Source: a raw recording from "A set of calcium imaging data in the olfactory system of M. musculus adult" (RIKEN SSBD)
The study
In vivo two-photon GCaMP imaging at several levels of the adult mouse olfactory system, comparing activity during nasal airflow (natural breathing, artificial sniffing or continuous flow) and during odors at several dilutions.

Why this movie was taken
It is one trial of a series pairing benzaldehyde or valeraldehyde (1:100) with continuous or periodic airflow. Here: benzaldehyde 1:100, continuous flow in place of sniff pulses (both inferred from file labels; the odor itself may be pulsed). Filmed: olfactory bulb, mitral/tufted cells, inferred to be dendrites in glomeruli; GCaMP variant not recorded. Both panels show the same 509 x 24 µm strip, 0.66 µm per pixel. Top: fluorescence (gray, gamma 0.8, lightly smoothed). Bottom: dF/F against the 47-52 s mean (4 µm blur, detector offset not subtracted): black no change, red +30%, yellow +80%, white +150% or more, blue -25%, cyan -50%. 207 frames, 0.106 s apart, each the mean of 3 scans, covering 47.0-68.8 s of a 76 s recording. Odor onset is not recorded; about 54 s is inferred from other trials. No motion or bleaching correction, so shifts or drift can mimic signal. It was not chosen for its content and may be uneventful.

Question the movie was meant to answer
Does fluorescence change along the strip around the odor period under continuous airflow, and if so where, when and in which direction?

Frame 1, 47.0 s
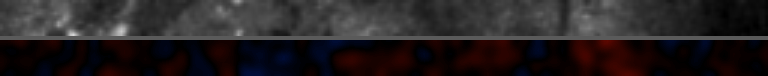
The strip most likely crosses several glomeruli of the olfactory bulb, where mitral and tufted cells spread their apical tufts. In the mouse, each glomerulus gathers axons from sensory neurons carrying one receptor type. Those axons release glutamate onto the tufts, while periglomerular and short-axon cells inhibit both partners. Calcium enters the tufts during synaptic drive and spiking, so GCaMP reports their activity, smoothed over tenths of a second or more. Mouse glomeruli have a median effective diameter near 78 µm [PMC12686850], so this 509 µm strip could sample about half a dozen. Sensory neurons also respond to airflow mechanically, and sniffing normally packages odor input into pulses. Steady flow removes that rhythm, so the trial asks what benzaldehyde does to mitral/tufted output without it, whether excitation, suppression or neither.

The network now appears to be at rest, probably several seconds before odor. Diffuse resting fluorescence fits packed dendritic neuropil. The few compact bright spots could be thick dendrites or small somata, and the narrow dark gap could be a vessel or a border between glomeruli. Calcium differs only weakly from the baseline mean, in patches of both signs; the clearest rise lies beside the dark gap, at only about +5-10%. Spontaneous activity or noise could each explain this in a single frame.

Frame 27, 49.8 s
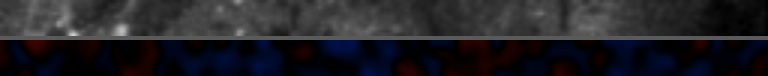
The mitral/tufted tufts show no sustained change in calcium, so the network still looks at rest before the inferred odor onset. The rise beside the dark gap at 47.0 s was not the start of a response: by 47.4 s that neuropil had dipped below its baseline mean, and it then hovered near it.

Much of the strip on the gap's side dipped weakly together at 47.4 s and again around 49.3 s, while the opposite end stayed mixed. Shared spontaneous drive could do this, since tufts in one glomerulus receive common input and are coupled to one another, and short-axon cells link glomeruli. But a full reversal in about 0.4 s is fast for many GCaMP variants. Slight focus shifts with pulse or breathing are at least as likely; the compact bright spots stay in place, arguing only against large sideways movement. An odor response should therefore outlast this flicker and keep to one glomerulus-sized territory.

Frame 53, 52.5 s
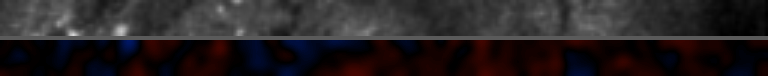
The mitral/tufted tufts still show no sustained calcium response, consistent with a bulb waiting for odor. Neuropil midway along the strip dipped weakly at 50.2-50.7 s, then rose slightly at 51.1 s together with most tissue up to the dark gap. By 51.6 s the weak rise had crossed the gap, but at 52.1 s the neuropil just before the gap was below baseline, and at 52.5 s it was slightly above it again.

This brief rise spans too much tissue to be one glomerulus responding, and it reverses too soon for lasting odor drive. Shared spontaneous input or small focus shifts remain the likeliest causes.

If the steady airflow is already on, any constant mechanosensory drive it gives the sensory neurons would be part of the baseline. A flat dF/F therefore means unchanging activity, which is not the same as silent tufts.

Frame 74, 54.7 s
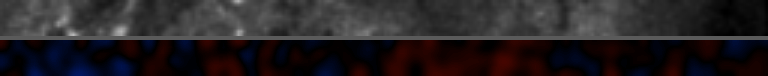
The mitral/tufted tufts show no lasting calcium change by 54.7 s, just past the inferred odor onset. That is too early to call benzaldehyde ineffective: odor must reach the epithelium, sensory neurons need roughly 0.1-0.2 s or more to transduce it, GCaMP adds its own lag, and the onset time is uncertain.

The largest swing came at 53.2 s, when neuropil along most of the strip up to the dark gap fell a few percent below baseline while tissue beyond it stood a few percent above; by 53.6 s this had largely reversed. Glomeruli on either side could receive different drive, but such a broad, small drop and recovery, each within about 0.4 s, more probably reflects tissue shifting in focus, perhaps differently on either side of a vessel.

At 54.0 s a compact spot midway along the strip brightened by about 15%, then faded within about 0.1 s. One dendrite or small cell may have fired briefly, though focus or noise could also do this. The weak rise before the gap at 54.7 s is still within the earlier flicker.

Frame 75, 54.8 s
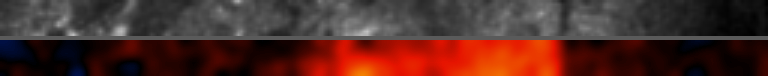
The mitral/tufted tufts in one stretch of neuropil have abruptly become active, probably in response to benzaldehyde. Calcium there jumps from near baseline to about +25-45% in roughly 0.1 s. The active territory runs about 160 µm from midway along the strip to the dark gap and stops sharply there, while tissue beyond the gap and at the opposite end barely changes. That confinement and size set it apart from the earlier flicker and make a focus shift unlikely, though it still has to persist.

The span exceeds a typical glomerulus and has two stronger zones, so two neighbouring glomeruli may be responding. The sharp edge supports reading the gap as a glomerular border or a vessel along one. The zone beside the gap is already a little further along than its partner. Such a synchronous rise probably reflects convergent sensory glutamate, amplified by coupling and bursting among the tufts.

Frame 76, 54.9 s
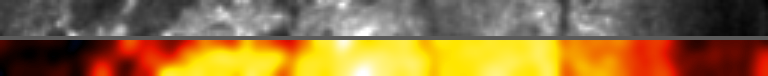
Mitral/tufted excitation has grown and spread to neighbouring neuropil within about 0.1 s. The two early zones now reach roughly +80-100%, with a small core near +150%. The stretch on their far side from the dark gap, almost silent at 54.8 s, has jumped to about +80%, while tissue just beyond the gap rises more weakly, around +30-60%. Dimmer seams split the strongest tissue into three territories, each about 80-90 µm wide, which supports separate glomeruli. The strip's two ends change much less, and the tissue brightens in place, so a focus shift is now very unlikely.

The gap is therefore not a limit on the response, as the 54.8 s frame suggested; it separates stronger from weaker activity.

At 1:100, benzaldehyde probably recruits several receptor types, with the most strongly driven glomeruli crossing threshold first. Lateral excitation could also contribute, as could GCaMP nonlinearity, which can hide the earliest calcium rise. Light from out-of-focus dendrites may add to the weaker rise beyond the gap.

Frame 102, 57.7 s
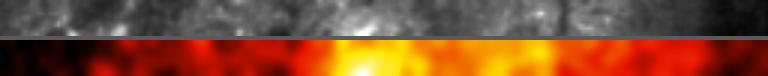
The mitral/tufted tufts fire a train of sharp, evenly spaced bursts, so something is now pulsing their input. The two glomeruli before the dark gap peak near 55.1, 55.7, 56.3, 56.9 and 57.5 s, at about +100-135%, fall to roughly +30-50% between, and are falling again at 57.7 s. The spacing is 0.60 s, and the tufts showed no such rhythm before the response. It matches the artificial-sniff interval used in this series' periodic trials, so pulsed odor, or flow pulsed during odor, is likelier than free breathing or intrinsic external tufted bursting.

The glomeruli share the beat but not its course. The territory farthest before the gap fires one of the strongest first bursts, about +135%, then drops to +15% by 55.9 s; its later bursts reach only about +20% and peak roughly 0.1 s after its neighbours. Neuropil well beyond the gap stays near +70-80% through the second burst, then fades stepwise. Such divergence argues against a common focus shift. Receptor adaptation or inhibition from periglomerular and short-axon cells could cause the collapse; the frames cannot separate these.

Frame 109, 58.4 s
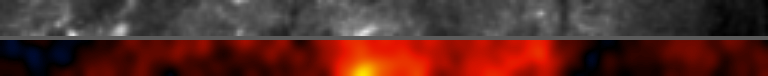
The mitral/tufted tufts of the two glomeruli before the dark gap fire the sixth burst of the train, on time and hardly weakened. Calcium drops to roughly +30-40% at 57.8 s, starts recovering at 57.9 s, peaks near +110-120% at 58.1 s and falls back to about +25-35% by 58.4 s. Neuropil just beyond the gap follows in step but more weakly, swinging from about +10% to +75% and back almost to baseline. The earlier collapsed territory reaches only about +25%, and does so near 58.2 s, when its neighbours are already falling; a common focus shift would not produce that delay.

Shared timing with unequal strength suggests one pulsed drive, weighted by each glomerulus's sensitivity. The drive is probably delivered from outside rather than generated by external tufted cells, because it keeps the 0.6 s step across glomeruli of very different strength. Losing nearly the whole swing within about 0.3 s also requires input that really stops between pulses and a fast GCaMP. The late, small bursts in the collapsed territory could come from weakened sensory drive or from inhibition that cuts off its early phase.

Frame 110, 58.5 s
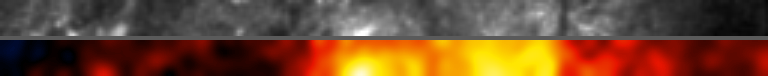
The mitral/tufted tufts of the two glomeruli before the dark gap start the seventh burst, 0.6 s after the sixth. In roughly 0.1 s calcium climbs from about +25% to +75% beside the gap, and from about +35% to +65% in the partner, where a small core exceeds +100%. Neuropil just beyond the gap rises in the same step, from near baseline to about +30%, while the earlier collapsed territory stays near +10%. The swing far exceeds the pre-odor flicker and keeps the same territorial boundaries, so a whole-strip focus shift remains unlikely, though movement could exaggerate it.

The glomerulus beside the gap again leads slightly, as it did at the start of the response; higher sensitivity or shorter input latency would explain that. The beat of about 1.7 Hz still fits pulses delivered with the odor better than breathing, which would be expected to vary from cycle to cycle. Fast recovery in the pulsing glomeruli suggests their excitability remains intact, whereas the quiet neighbour probably remains adapted or inhibited.

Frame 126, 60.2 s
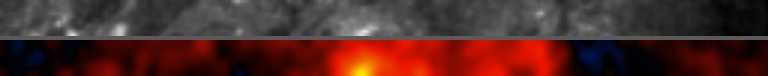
The tufts of the two glomeruli before the dark gap keep bursting together, with peaks near 58.7, 59.3 and 59.9 s at about +110-120% and falls to roughly +25-40% between. The bursts are the seventh to ninth of a train that has held a 0.60 s interval to within about 0.01 s. Such regularity points to an imposed rhythm, most probably pulsed odor delivery, rather than breathing or intrinsic bursting, though stimulus timing was not recorded.

Just beyond the gap, neuropil follows in step, with peaks near +60-65% and troughs close to baseline, slightly below it at 60.2 s. Its bursts have shrunk from almost +100% at the second pulse, while the two strong glomeruli have lost little, so adaptation or inhibition differs between neighbours. Inhibition after each burst could cause the undershoot, but so could focus. The stronger glomeruli keep a raised floor, probably calcium not cleared between pulses or ongoing drive.

The collapsed territory rises only to about +15-20% with each pulse, slightly later than its neighbours. That delay favours its own residual input over scattered light or shared movement.

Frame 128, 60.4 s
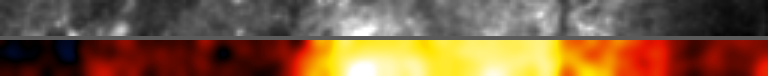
The two glomeruli before the dark gap enter their tenth burst, keeping the 0.6 s step. The upstroke takes about 0.2 s and is not perfectly uniform. By 60.3 s the tufts next to the gap have climbed from about +25% to +70%, while the other glomerulus lags near +55%; by 60.4 s both reach about +105%. The tufts beside the gap have led on every upstroke since 54.8 s, by a few hundredths of a second, so the order is consistent. It fits two glomeruli sharing a drive but reaching threshold slightly apart, perhaps because their receptors differ in sensitivity.

Just beyond the gap, neuropil rises from slightly below baseline to about +55%, tapering to +30% across roughly 65 µm before dropping off. That glomerulus-sized extent suggests its own weaker response rather than scattered light alone. Any inhibition behind the earlier undershoot was brief. The collapsed territory stays low, so its adaptation or suppression persists.

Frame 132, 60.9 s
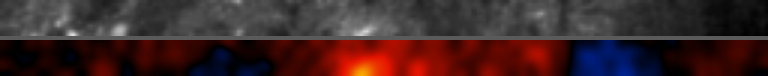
The tufts of the two glomeruli before the dark gap end their tenth burst and are still silencing at 60.9 s. Calcium holds near +100-115% through 60.5-60.6 s, then falls over about 0.3 s to roughly +25% in the partner and +15% beside the gap. The next upstroke is only just due, so the rhythm is not yet broken, but both glomeruli have sunk below every earlier floor between bursts. The drive is probably weakening, or inhibition is building.

The glomerulus next to the gap falls slightly first, as it rises first, while a core in its partner stays near +45%. A shorter input latency beside the gap would give both leads; slower calcium clearance in that strongly activated core could explain the remainder.

Just beyond the gap, neuropil drops about 10% below baseline across roughly 40 µm, lying within its excited territory. That supports inhibition following excitation, probably from periglomerular cells, or loss of tonic drive, although local focus change remains possible.

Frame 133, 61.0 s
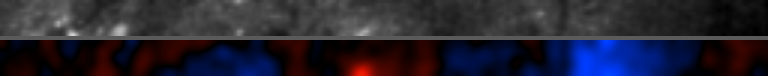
The mitral/tufted tufts have lost the raised calcium floor that separated earlier bursts, so the excitatory drive has probably stopped. By 61.0 s the glomerulus next to the gap has slipped from about +15% to slightly below baseline, and its partner keeps only a small core near +20-30%. A burst keeping the 0.6 s step should be rising now, and none is.

Just beyond the gap, the drop deepens within about 0.1 s to roughly 20% below baseline, fading over about 75 µm and so spreading past the stretch that dipped at 60.9 s. A fall below baseline requires resting calcium to lose, so these tufts were probably tonically active before odor, perhaps driven by airflow. Periglomerular or short-axon inhibition could now silence them, as could reduced sensory input.

The end of the odor pulses is the simplest reason for the pause. Because the collapsed territory dips slightly too, focus may contribute, but bleaching is too slow for this step.

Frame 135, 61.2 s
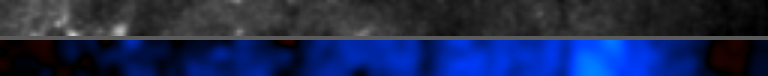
The mitral/tufted network has moved from ending its burst to broad suppression, with calcium below the pre-odor baseline across most of the strip. The glomerulus next to the dark gap falls from just below baseline to about -20% within 0.2 s. Its partner follows to about -15%, its last active core fading between 61.1 and 61.2 s. Tufts beyond the gap, already suppressed, deepen to nearly -30%, and the collapsed territory dips more weakly. The eleventh burst, due to peak near 61.1 s, does not come.

The suppression seen just beyond the gap at 61.0 s was therefore the leading part of a wider event. The strongest responders are still falling, and leftover calcium may mask their suppression, so its depth cannot yet be compared with earlier excitation. Loss of shared tonic sensory drive would fit the breadth; elsewhere, suppressed mitral/tufted calcium nearly always came with reduced glutamate input rather than clear lateral inhibition [PMC8059884]. Inhibition through short-axon and periglomerular cells remains possible. The near-baseline seam between the two glomeruli and the little-changed strip ends argue against uniform dimming, but a tilted focus shift remains possible.

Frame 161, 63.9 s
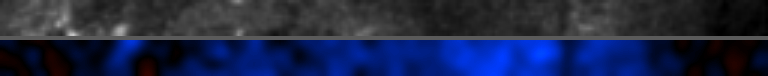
The mitral/tufted tufts pass through a lasting post-burst suppression, then recover glomerulus by glomerulus. The two strongest responders sink to about -25 to -30% by 61.6-62.1 s, matching the tissue just beyond the dark gap, which reached nearly -30% earlier. Detector offset means the true falls are probably larger.

Neuropil just beyond the gap, suppressed first, recovers first, returning to about -14% by 62.7 s. The partner glomerulus follows to roughly -12%, while the one beside the gap still sits near -20% at 63.9 s. This order along glomerular borders makes a focus shift unlikely.

No burst appears in any frame, so the earlier pulses depended on the odor period. Suppression lasting seconds outlives fast GABA-A inhibition after one burst. Adapted sensory neurons could be losing airflow-driven firing, since mechanical and odor responses share the cAMP pathway [PMC12506969]. In companion periodic-airflow trials, airflow-locked pulses in these glomeruli also nearly vanished for about 1.5-2 s after odor, which fits; GABA-B inhibition of sensory terminals or mitral/tufted afterhyperpolarization could contribute.

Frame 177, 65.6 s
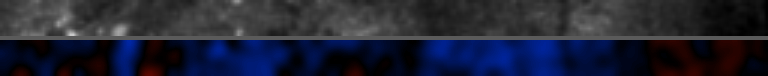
The mitral/tufted tufts are slowly leaving suppression, and the glomeruli still recover unevenly. The glomerulus beside the dark gap holds near -17 to -20% through 65.0 s, then eases to about -10% by 65.6 s, most of it between 65.0 and 65.3 s. Its partner climbs from about -12% almost to baseline. The once-collapsed territory stays near -7 to -9%, hardly recovering although its strong excitation ended first. Duration of firing therefore does not simply set recovery; local inhibition or slow return of sensory drive could.

Just beyond the gap, tufts waver between about -15% and -5%, recovering only irregularly.

No burst appears in any frame, strengthening the view that the pulses needed odor. Farther beyond the gap, neuropil has come back to about baseline or just above it. Slow drift could also contribute to small changes, since fixed opposite-signed patches flank one bright spot.

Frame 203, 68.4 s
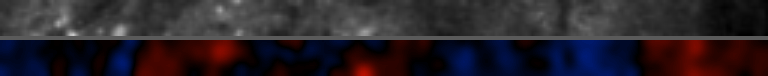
The mitral/tufted tufts drift back toward their pre-odor calcium level, still unevenly and without any burst. Beside the dark gap, the glomerulus dips again to about -15% near 65.8-66.2 s, wavers, and ends near -3%; its partner joins that dip, near -10%, then returns to baseline or just above. Such shared wobble resembles the pre-odor flicker, so spontaneous activity or focus shifts could explain it. The once-collapsed territory reaches near baseline from 67.0 s. Suppression now lingers mainly around the gap, probably from slow return of tonic sensory drive or persistent local inhibition.

Compact spots within the partner (68.0-68.4 s) and the collapsed territory (68.3-68.4 s) reach about +15-25%, perhaps single dendrites or small cells resuming spontaneous firing, though small displacement could do the same. Farther beyond the gap, neuropil climbs to about +10-15%. Focus drift could contribute, but a late rise in the same tissue recurs in companion benzaldehyde trials and is absent, with lasting suppression instead, in two valeraldehyde trials with similar small tissue shifts. That makes an odor-dependent rebound or disinhibition more likely.

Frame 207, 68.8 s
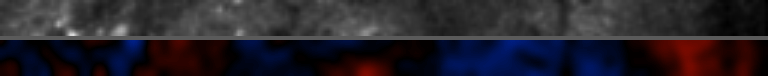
The mitral/tufted tufts have nearly settled, but recovery is not quite complete as the movie ends. The glomerulus beside the dark gap stays about 5% below baseline, as does neuropil just beyond the gap, a residue hardly larger than the pre-odor flicker, while the partner sits at baseline or slightly above. No burst appears in these frames, about 14 s after response onset.

The compact spot in the collapsed territory fades by 68.6-68.7 s, so one dendrite or small cell may have fired briefly. The partner's spot persists near +15-20% on an already bright structure, so displacement explains it at least as well as resumed firing. The tissue farther beyond the gap stays about +10% high; an odor-dependent rebound remains the better reading, with drift as a possible contributor where neuropil gives way to darker tissue.

Overall, under apparently continuous airflow, the trial shows glomerulus-specific excitation from 54.8 s, ten bursts 0.6 s apart ending by 60.9 s, then suppression with slow recovery. That probably reflects benzaldehyde-driven input arriving in pulses, followed by reduced tonic sensory drive or inhibition; without recorded odor timing, the pulse source is inferred.

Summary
In the olfactory bulb, sensory axons excite mitral/tufted tufts within glomeruli, while local interneurons restrain both. GCaMP reports the resulting calcium. From 47.0 to 54.7 s the tufts showed only weak, reversing flicker of a few percent. At 54.8 s, probably when benzaldehyde arrived, two glomerulus-sized territories before the dark gap became active, and by 54.9 s a third territory and neuropil beyond the gap had joined.

The two strongest fired ten bursts exactly 0.60 s apart (peaks 55.1 to 60.5 s, about +100-135%), with little loss of strength, while neuropil just beyond the gap faded from almost +100% to +55%. The third territory reached about +135% in the first burst, fell to +15% by 55.9 s, and then made only small, slightly late bursts. No eleventh burst came. Calcium then fell below baseline, first just beyond the gap, then across most of the strip by 61.2 s, reaching about -25 to -30%. Recovery was slow and uneven and nearly complete at 68.8 s, with tissue around the gap about 5% low. Lost tonic sensory drive or interneuron inhibition probably explains the suppression.

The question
The movie answers where, when and in which direction. Fluorescence rises from 54.8 s, strongest in the roughly 160 µm before the dark gap, spreads by 54.9 s, pulses ten times until 60.9 s, then drops below baseline across most of the strip (61.0-62.1 s) and largely recovers by 68.8 s. A second continuous-flow trial repeats this pattern. Sharp territories, separate time courses and tissue shifts below 1 µm make focus an unlikely cause of the main response.

The cause is less certain because stimulus timing is unrecorded. Companion trials show what airflow adds: with periodic flow the tufts pulse every 0.6 s before odor too, whereas here they are flat until the response. The 0.6 s beat during odor therefore most probably comes from pulsed odor, or flow that became pulsed with it. With so few trials, effects of airflow on response size are provisional.

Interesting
1. Airflow mode seems to change which glomeruli keep answering. The third territory fell to bursts of about +20% in both continuous-flow benzaldehyde trials but kept about +50-80% in both periodic ones. I am confident of the difference in these four trials, not of its generality. Repeating both modes with recorded odor concentration and nasal flow would test it.

2. That territory's collapse took less than 1 s while its neighbours kept bursting. It could be receptor adaptation or lateral inhibition. I am fairly sure of the divergence and unsure of the mechanism. Imaging sensory terminals alongside tufts, with and without GABA blockers, would show whether input or output fails.

3. Suppression lasted seconds, and in periodic trials airflow-locked pulses nearly vanished for about 1.5-2 s after odor and then regrew. That favours tonic, airflow-driven input that odor temporarily disables; adaptation through the shared cAMP pathway [PMC12506969] is one candidate, inhibition another. A late rise far beyond the gap appears in the benzaldehyde trials but not the two valeraldehyde ones, so it looks like odor-dependent rebound more than drift. Stopping airflow without odor, blocking GABA-B receptors, and imaging a calcium-insensitive reference dye would test this.

